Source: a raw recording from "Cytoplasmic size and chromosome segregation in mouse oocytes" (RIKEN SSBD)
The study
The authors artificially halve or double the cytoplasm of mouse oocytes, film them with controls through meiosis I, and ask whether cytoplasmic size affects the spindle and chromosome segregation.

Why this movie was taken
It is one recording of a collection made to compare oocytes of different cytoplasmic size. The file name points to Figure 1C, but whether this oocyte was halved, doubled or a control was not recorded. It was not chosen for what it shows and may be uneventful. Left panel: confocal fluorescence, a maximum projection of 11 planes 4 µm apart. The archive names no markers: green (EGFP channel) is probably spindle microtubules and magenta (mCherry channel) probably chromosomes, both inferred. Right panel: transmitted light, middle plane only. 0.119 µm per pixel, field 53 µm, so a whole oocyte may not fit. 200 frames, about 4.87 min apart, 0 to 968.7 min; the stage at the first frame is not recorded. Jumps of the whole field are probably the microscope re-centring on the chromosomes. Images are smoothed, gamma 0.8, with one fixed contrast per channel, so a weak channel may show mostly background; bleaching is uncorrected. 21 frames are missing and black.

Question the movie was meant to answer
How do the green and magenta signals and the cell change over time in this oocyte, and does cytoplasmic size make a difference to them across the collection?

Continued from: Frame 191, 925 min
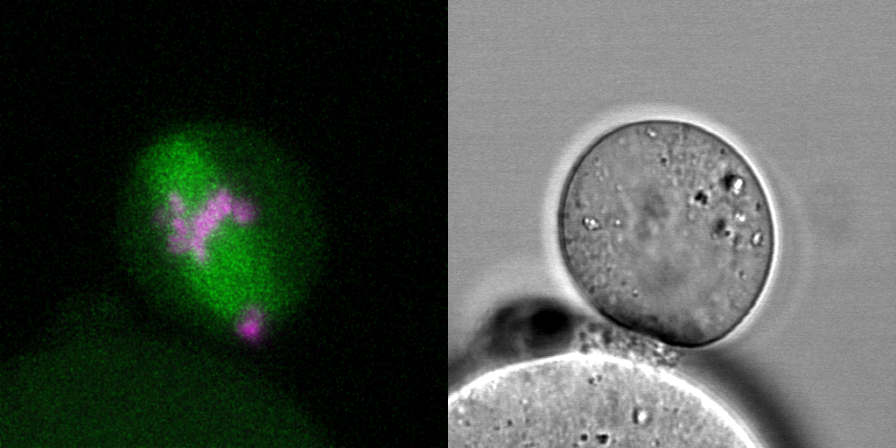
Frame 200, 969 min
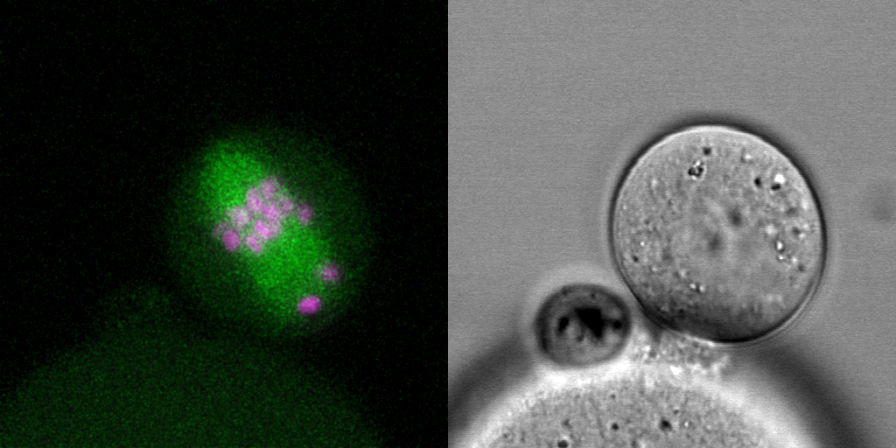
The polar body ends the recording still arrested in its second meiosis, about 5 h after its plate first formed, with no anaphase. From 954 min its compact plate opened in projection into a cluster of separate rounded bodies, presumably dyads, about 8 µm deep along the spindle. They form no two opposing sets. The spindle shortened in projection at the same time, from about 25 to 22 µm, so this is probably a tilted spindle with its plate seen more obliquely, perhaps also loosening; anaphase would have lengthened it.

The unaligned group split again into two bodies about 4.5 µm apart, as at 774-803 and 857 min, so they are probably separate dyads that overlapped in projection. They now lie about 10 and 12 µm from the plate's centre, against 14 µm before. The same tilt would bring them nearer in projection, so this is weak evidence that either has begun to congress, and neither has joined the plate.

The neighbouring fragment still shows no chromosome marker. The oocyte's own spindle remains unseen, and this cell alone cannot show whether cytoplasmic size caused the misalignment.

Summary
A mouse oocyte builds its meiotic spindle without centrioles, uses it to separate homologues, and normally expels one set in a small polar body. This oocyte lost its nucleolus and condensed its chromatin between 5 and 15 min, indicating germinal vesicle breakdown. The presumed microtubule marker formed a ball by 54 min and an ellipsoid spindle by 92 min, with a chromosome plate by 175 min. The spindle reoriented, and by 389-409 min lay parallel to the nearest surface as its chromosomes moved from about 17 to 11 µm beneath it.

Anaphase began between 409 and 414 min and furrowing by 419 min. The spindle then rotated across the boundary, and an unusually large polar body was extruded by 438 min, while the other cortical lobe collapsed to a sphere without visible chromosomes. The midzone bundle persisted until about 482 min and was gone by 501 min. Without reforming nuclei, the oocyte rebuilt a spindle by 511 min and the polar body by 521 min. The polar body gathered most chromosomes into a plate by 652-681 min and held it to 969 min, with two bodies unaligned and no anaphase.

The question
Partly answered. The movie shows the sequence well: microtubule signal grows from diffuse to spindle, midbody and second spindles, while the chromosomes condense, align, split into two sets and partly realign (0, 54, 175, 414, 462, 681 and 969 min). Meiosis I ended in two sets with no lagging chromatin visible by 438 min, but the dyads overlap too much to count, so accuracy is unproven.

The movie cannot answer the size question. Its arc suggests a diameter near 55-58 µm, against 70-80 µm for typical mouse oocytes (PMC4728387), compatible with a halved oocyte, but treatment is unrecorded. Two other recordings of the collection with larger arcs (about 65-74 µm) had meiosis I spindles of up to 26-27 µm, often 17-19 µm wide, against 23-24 by 15 µm in late meiosis I here. This hints at a smaller spindle in the smaller cell, but the sample is tiny and tilt is uncontrolled. The oocyte's second-meiotic outcome after 662 min was out of view.

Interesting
1. The polar body was about 26 µm across, roughly a tenth of the oocyte's estimated volume. Furrowing beside a spindle still parallel to the surface could explain it; deep early furrows enlarge polar bodies in other mouse oocytes (PMC7341875). Another recording with a larger oocyte also furrowed between two lobes, one of which became a sphere, so this route is not special to small cells. The large size is clear, the cause only plausible. Compare spindle angle at furrowing and polar-body volume across measured oocyte sizes, and perturb actin.

2. The polar body built its own spindle and held a metaphase-like plate for about 5 h. Polar bodies in other recordings of the collection also hold microtubules around chromosomes, so this need not depend on this one's size. It may have inherited enough cytoplasm to sustain CDK1 activity. The plate is clear; the cause of arrest is unknown. Inhibit Mps1 to test the checkpoint, deplete Emi2, and relate plate stability to polar-body volume.

3. Two bodies, probably dyads, stayed near one pole of that spindle. They may lack attachment to the opposite pole, or the confined spindle may hinder congression. A polar body in a larger oocyte of the collection also left bodies at its spindle ends, so small oocyte size is not required. Persistence is fairly certain, dyad identity less so. Label kinetochores and cold-stable microtubules, and score misalignment in polar bodies of different sizes.

